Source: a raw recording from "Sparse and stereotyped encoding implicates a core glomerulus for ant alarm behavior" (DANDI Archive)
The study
The authors image odour-evoked calcium responses in the antennal lobe, the brain's first smell centre, of living clonal raider ants (Ooceraea biroi). They ask how alarm pheromones are represented across glomeruli and how alike this is between individuals. The collection covers alarm pheromones, general odorants and a paraffin oil control.

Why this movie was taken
It is one of many recordings, not chosen for what it shows, from the unilateral alarm pheromone set. A worker 98-104 days into adulthood, expressing GCaMP6s in olfactory sensory neurons (ObirOrco-QF2, 15xQUAS-GCaMP6s; also ie1-DsRed), received 12% 4-methyl-3-heptanone from 2.3 to 7.3 s. Right antennal lobe; up is lateral, right anterior, though the picture may be rotated or mirrored. Left panel: fluorescence of the sensory axons, brighter as calcium rises, dim planes boosted. Right panel: largest dF/F among planes against the first two volumes, black 0% or less to white +185%; falls are not shown, and movement or depth drift can cause speckle, patches or bright edges. Maximum projection of 8 of 33 planes (35-140 µm deep, 15 µm apart), so depth is lost. Sideways movement was corrected plane by plane; bleaching was not. 40 volumes, about 1.2 s apart, 0-47.18 s; 0.385 µm per pixel.

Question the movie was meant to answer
Does fluorescence in the antennal lobe change around the odour pulse, and if so where, when and for how long?

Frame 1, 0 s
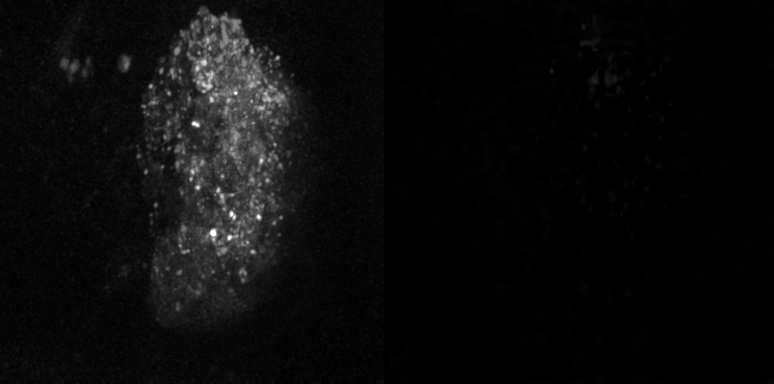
The antennal lobe is at rest, awaiting an alarm pheromone that will test which of its input channels carry the signal. Olfactory sensory neurons in the antenna send axons here, and work in insects generally shows that axons from neurons sharing an odorant receptor converge on the same glomerulus, where they synapse onto projection neurons and local interneurons. Clonal raider ants have roughly 500 glomeruli. When an odorant opens receptor-Orco channels, spikes reach the axon terminals and voltage-gated calcium channels open. GCaMP6s reports that presynaptic calcium, not the output of the lobe, and it decays over seconds, so it can outlast the spiking.

At 0 s, before the 4-methyl-3-heptanone pulse, the GCaMP-labelled axons already outline an elongated lobe, packed with fine granular signal and brightest puncta scattered through it. This is resting fluorescence, set by axon density and expression as well as calcium; the puncta are possibly dense terminals or indicator aggregates, so brightness alone does not show activity. The dF/F is near zero almost everywhere, as expected for a volume that helps define its own baseline. Faint patches near the probable lateral end could reflect spontaneous activity or slight tissue movement between the two baseline volumes.

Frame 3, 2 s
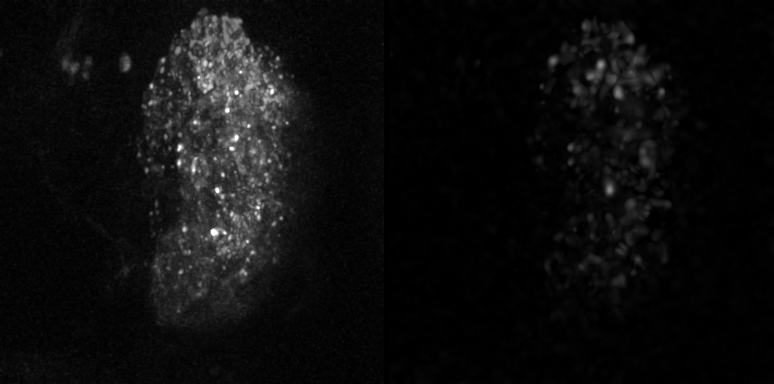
The olfactory axons show no separable odour response yet; the tissue or focus is probably still settling early in the recording. By frame number this volume falls near 2.4 s, about 0.1 s after the pulse's nominal start; any evoked signal would need the odour to reach the antenna, spikes to travel to the lobe and calcium to load GCaMP6s while the planes are being scanned.

After a quiet 1 s volume, dF/F rises in many small patches along almost the whole lobe, strongest near the probable lateral end, with one compact spot mid-lobe. The quiet before is partly built in, because those two volumes define the baseline. Resting puncta change their pattern at the same moment, and two other recordings from this ant, one at a sixteen-fold lower dose, show a similar lobe-wide rise at the same time. That favours a shift in depth, which would create such scattered gains without calcium entry. A receptor-driven response should instead climb at a few sites while their neighbours stay steady.

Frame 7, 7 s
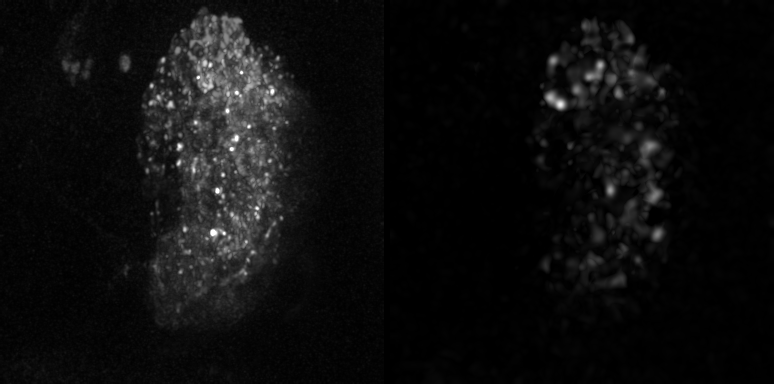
A small set of olfactory axon terminals is now very probably taking up calcium in response to 4-methyl-3-heptanone, while most of the lobe stays near its earlier level. Two adjoining compact spots at the probable posterior margin, about 5 µm apart and near the lateral end, are absent at 4 s, emerge at 5 s, brighten sharply by 6 s and hold at 7 s. Three patches along the opposite margin build from 5-6 s to 7 s. This local, stepwise growth during the pulse fits receptor-driven spiking loading GCaMP6s in a few glomeruli. The lag of 1.3-2.5 s may reflect odour travel time as well as indicator kinetics. Spots only 5 µm apart may be two clumps of terminals within one glomerulus.

The mid-lobe spot seen at 2 s stays flat, and the lateral cluster, after growing at 4 s, stays flat too, as a lasting depth shift would. The resting puncta elsewhere are steady from 5 to 7 s, so movement explains the growing sites poorly. The same paired spots rise at nearly the same time in two other recordings from this ant.

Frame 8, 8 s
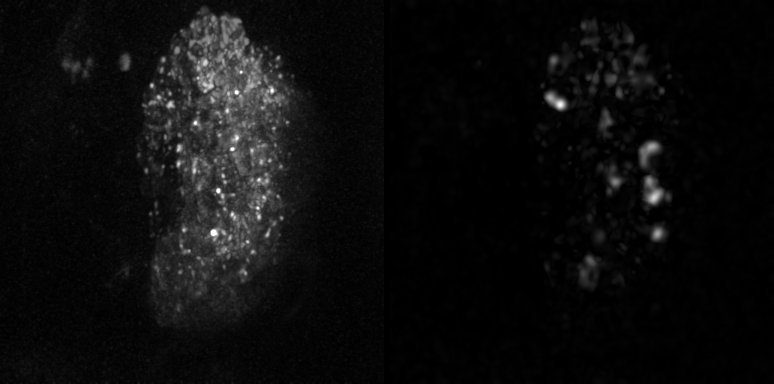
Olfactory axons at a few small sites keep their calcium high or raise it further, although by frame number this volume falls about 1.2 s after the pulse's nominal end. The paired posterior spots hold. Along the probable anterior margin, the faint patches of 7 s become a bright crescent and a brighter, lobed patch below it, and the small spot beyond them brightens by about a quarter. The crescent may be terminals filling one glomerulus's rim, or two neighbours. Continued gain could reflect odour lingering at the antenna, the delivery lag and slow GCaMP6s kinetics; the frames cannot separate these.

Meanwhile the scattered speckle loses about 40% and the lateral cluster seen since 2 s almost disappears, probably because the tissue moved back toward its baseline depth. The original mid-lobe spot fades too, leaving a patch nearby. Those early signals were therefore probably movement. The posterior and anterior sites hold or grow through the same shift, which is strong evidence that their axons really carry more calcium. Fainter new patches mid-lobe, in the lateral half and toward the medial end remain unproven.

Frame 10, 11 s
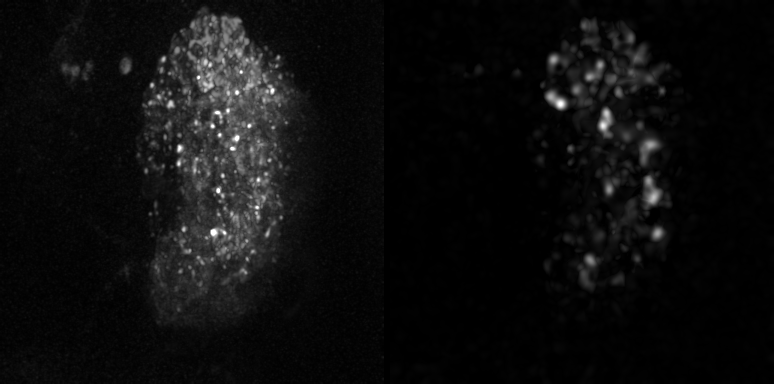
The olfactory axons in the main responding sites still hold raised calcium about 3.6 s after the pulse's nominal end. The paired posterior spots are at their highest so far. Along the probable anterior margin, the crescent and the small spot stay within about a tenth of their peaks, and the lobed patch slips by about a tenth. The sites have therefore not clearly diverged; residual odour, continued spiking or slow calcium clearance could keep them all high.

A central patch in the lateral half, absent at 7 s and faint at 8 s, more than doubles in dF/F by 11 s. Its terminals are probably taking up calcium: bright puncta appear right there in the fluorescence, while nearby structures change little. A delayed or offset response is possible, but no rise appears at the matching place in two other recordings from this ant, so a spontaneous burst is at least as likely. The weaker patches that return across the lateral end, together with faint gains outside the lobe, instead fit the tissue slipping back to its shifted depth.

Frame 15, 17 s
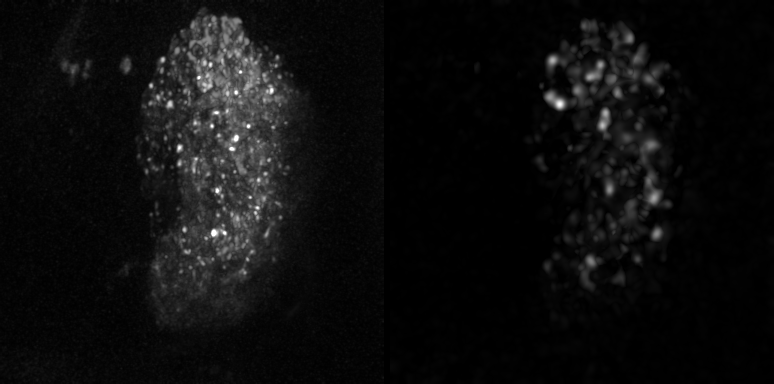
The olfactory axons along the probable anterior margin are slowly clearing calcium together, while the paired posterior spots barely recover. By 17 s the crescent, the lobed patch and the small spot have each lost only about a quarter to a third of their peak. A rise around the pulse followed by graded decline fits receptor-driven spiking that wanes as odour leaves the antenna, with terminals pumping calcium out. Slow odour clearance could explain the long residual signal.

The paired posterior spots hardly change, about 9.6 s after the pulse's nominal end. GCaMP6s decay alone is unlikely to sustain such a plateau. A shifted depth is also a poor explanation, because these spots were absent after the early shift and held steady when the tissue moved at 8 s, so their terminals probably keep receiving input or clear calcium slowly. The central patch loses about a quarter, much like the anterior sites. The lateral patches mostly keep their places and shapes, favouring lasting displacement there. Weak, fine speckle still spreads medially, consistent with continuing drift.

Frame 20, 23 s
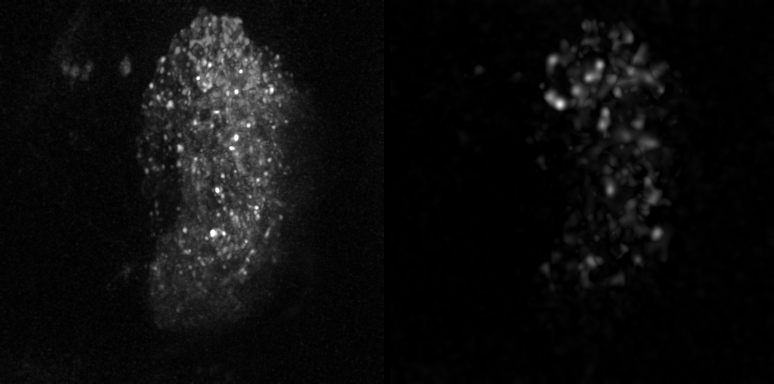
The olfactory axons along the probable anterior margin keep returning toward baseline about 15.7 s after the pulse's nominal end, while the paired posterior spots stay raised. The crescent and the lobed patch both fall to about half their peaks, mostly from 18 s onward. The crescent softens into a diffuse band and the lobed patch into fainter pieces, so drift may blur what remains of each. The small spot beyond fades only slightly. This long tail probably reflects weak residual spiking or slow calcium clearance; bleaching would not pick out these sites so selectively.

The paired posterior spots lose only about a tenth of their peak, so calcium in these terminals outlasts that at the anterior margin, through continued spiking or slower clearance. Most lateral patches also keep their places, shapes and nearly their brightness, but these arose at 2 s with the depth shift and are best read as displacement. The central patch dims gradually, as a decaying calcium rise would. No new site clearly joins, so there is no sign of a second wave of recruitment.

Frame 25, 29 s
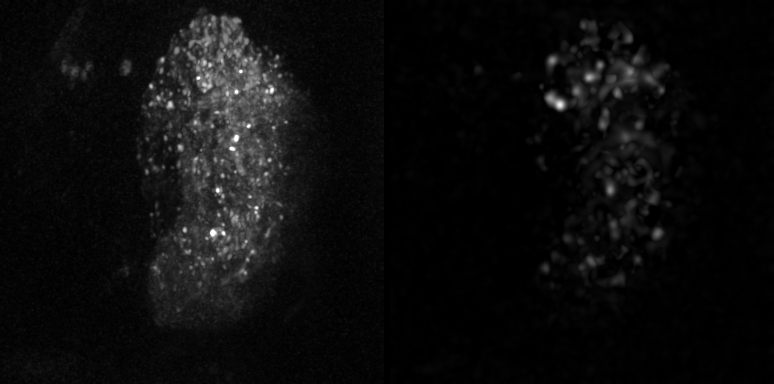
The antennal lobe shows no new recruitment about 21.7 s after the pulse's nominal end; its olfactory axons are probably in the last part of recovery along the anterior margin. The lobed patch fades to about a quarter of its peak, in weak fragments. The crescent's remnant loses its brighter streak by 25 s, leaving a diffuse band no stronger than the speckle around it, so any residual calcium there can no longer be separated from drift. The small spot beyond still persists, only slightly dimmer.

Elsewhere, the medial speckle and parts of the lateral cluster strengthen at 25 s, drop at 27 s, then partly return. Such a brief, shared dip fits a small depth movement better than terminals firing together. The paired posterior spots stay bright through it, and the central patch passes through it without a dip while continuing its slow decline. This supports sustained presynaptic calcium in the paired spots, and slow clearance at the central patch, rather than a steady depth offset.

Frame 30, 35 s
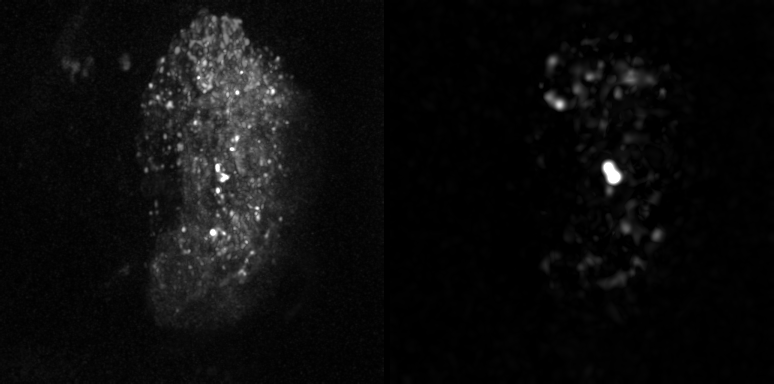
The olfactory axons at one mid-lobe site very probably undergo a strong, late calcium rise about 23-28 s after the pulse's nominal end. A faint oblong patch emerges beside a weaker spot at 30-31 s, brightens at 33 s, reaches the top of the dF/F scale by 34 s and stays there at 35 s. Bright new resting-channel puncta appear there too. The two lobes lie only about 4 µm apart, so they could be clumps of terminals within one glomerulus, or two small neighbours.

Depth drift is an unlikely main cause, because the site climbs while its neighbours barely change. Spontaneous bursting of neurons sharing a receptor is plausible: another recording from this ant and one from a different ant also show isolated late surges, at other sites. A stray odour, or calcium overload in damaged axons, is also possible. The long delay argues against a direct response to the pulse.

At 35 s, many lateral-end patches and much of the speckle drop together by roughly a third, supporting a depth offset for those. The paired posterior spots barely change, as expected if their terminals still hold calcium.

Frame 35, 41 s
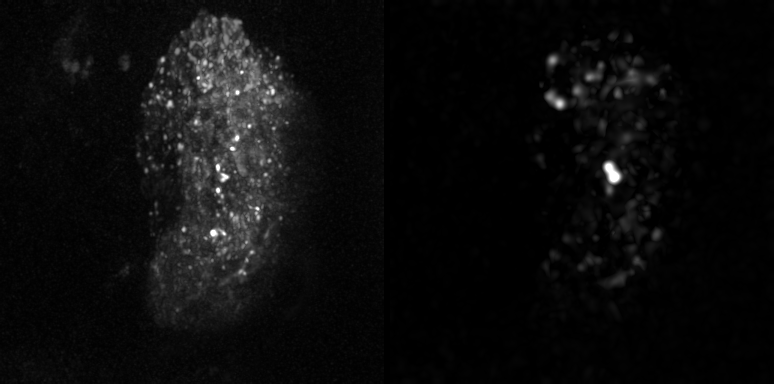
The axon terminals at the late mid-lobe site are probably past their calcium peak but clearing it very slowly, about 34 s after the pulse's nominal end. The two-lobed site stays at the top of the dF/F scale, yet its saturated area narrows from 36 s onward, especially in the more lateral lobe. Its bright puncta remain in place. Clipping hides the true peak, so the shrinking rim is the best sign of decline. GCaMP6s decay alone should have dimmed it more over six seconds, so tapering but continued spiking is probable; impaired calcium clearance in stressed or damaged axons is also possible. A short burst now looks less likely.

Around it, no other site joins the rise. The lateral patches that dropped at 35 s partly return from 38 s, in their former places and with more fine speckle, again fitting small depth shifts. The paired posterior spots hold at about four fifths of their peak, still following their own slow decline rather than the speckle, and the anterior margin shows no renewed response.

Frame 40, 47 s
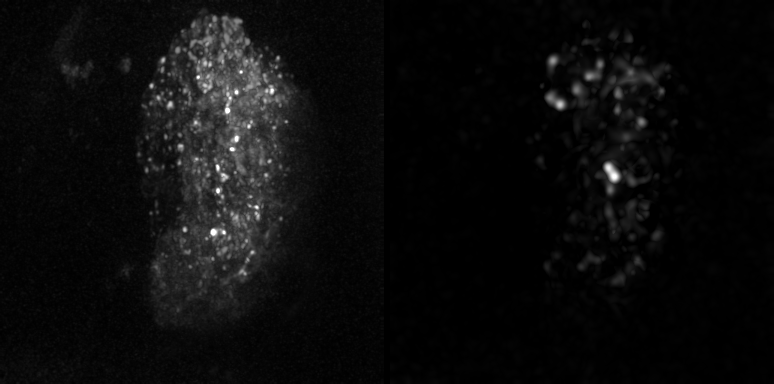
The axon terminals at the late mid-lobe site are slowly lowering their calcium, but remain strongly raised when the recording ends about 40 s after the pulse's nominal end. Their saturated area shrinks sharply from 42 s, the more lateral lobe slips off the top of the dF/F scale, and the puncta dim by 47 s; roughly half of the fluorescence gained by 35 s has gone. This decline over more than ten seconds fits waning spiking, or slow calcium clearance in stressed axons, better than GCaMP6s decay alone.

Two small patches emerge in the lateral half at 46-47 s, one beside a newly bright punctum. Local calcium entry is possible, but at 47 s thin arcs and streaks also appear near the late site, suggesting that boundaries of neighbouring glomeruli have shifted.

The paired posterior spots end about a quarter below their peak, so their terminals have begun to recover but still hold much of the calcium gained during the pulse. The anterior margin shows no renewed response. Both places remain the best candidates for an odour response, the anterior one recovering far more completely.

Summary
Olfactory sensory axons bring receptor signals from the antenna into the antennal lobe, where, in insects generally, axons sharing a receptor converge on one glomerulus. GCaMP6s here reports calcium in those axons, not the lobe's output. The scattered dF/F at 2 s was probably movement. During the 4-methyl-3-heptanone pulse, a few small sites brightened: paired spots at the probable posterior margin from 5 s, and a crescent, a lobed patch and a small spot along the probable anterior margin, strong by 8 s. The crescent and lobed patch stayed near peak to 11 s, fell to about half by 21-23 s and were nearly gone by 30 s; the small spot faded more slowly. This fits receptor-driven spiking followed by calcium clearance. The paired spots declined by only about a quarter by 47 s. A central patch rose at 8-11 s, after the pulse, then faded. At 30-31 s a separate mid-lobe site began to rise, reached the top of the scale by 34 s, and was declining but still bright at 47 s. Shifting speckle elsewhere points to depth drift.

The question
Yes, largely: fluorescence changes around the pulse, in a few sites rather than across the lobe. Related work likewise found few of the roughly 500 glomeruli responding to this odour (PMC11265976). The anterior sites build from 5-6 s, are strong at 8-11 s and decline over about 20 s, the small spot longer. The paired posterior spots start at 5 s and stay raised to 47 s. They held through depth shifts at 8, 27 and 35 s that cut the speckle by a quarter to 40%, so they probably carry real calcium. All these sites also respond in a second 12% recording from this ant. The central patch does not recur there, and the late mid-lobe rise is too delayed to be a direct response. Drift, hidden falls and the lack of a paraffin oil comparison limit certainty.

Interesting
1. Axon terminals at one mid-lobe site show a strong rise more than 20 s after the pulse and stay bright for over 10 s. This could be spontaneous bursting, a stray odour or calcium overload in damaged axons. Isolated late surges at other sites in other recordings make bursting somewhat more likely. I am fairly sure calcium rose, but unsure why. Long recordings without odour, before and after antennal nerve cut, would help.

2. The sites seem to differ in sensitivity and recovery. The paired spots recover least here, and at a sixteen-fold lower dose in this ant they and the small anterior spot still respond clearly, whereas the crescent and lobed patch do not rise clearly above speckle. Their neurons may carry more sensitive receptors or keep firing longer. Confidence is moderate, with one low-dose recording that drifted. Repeated pulses at several concentrations, with GABA receptor blockers, could test this.

3. The crescent may be sensory terminals confined to one glomerulus's outer rim, as in honeybees, where stained sensory axons were mainly restricted to the outer regions of glomeruli (PMC4148592). Its similar shape in a second recording from this ant makes a shifted edge less likely, but two neighbouring glomeruli could look similar, so confidence is low to moderate. Finer depth sampling with a calcium-insensitive axon label and a synaptic counterstain would distinguish them.

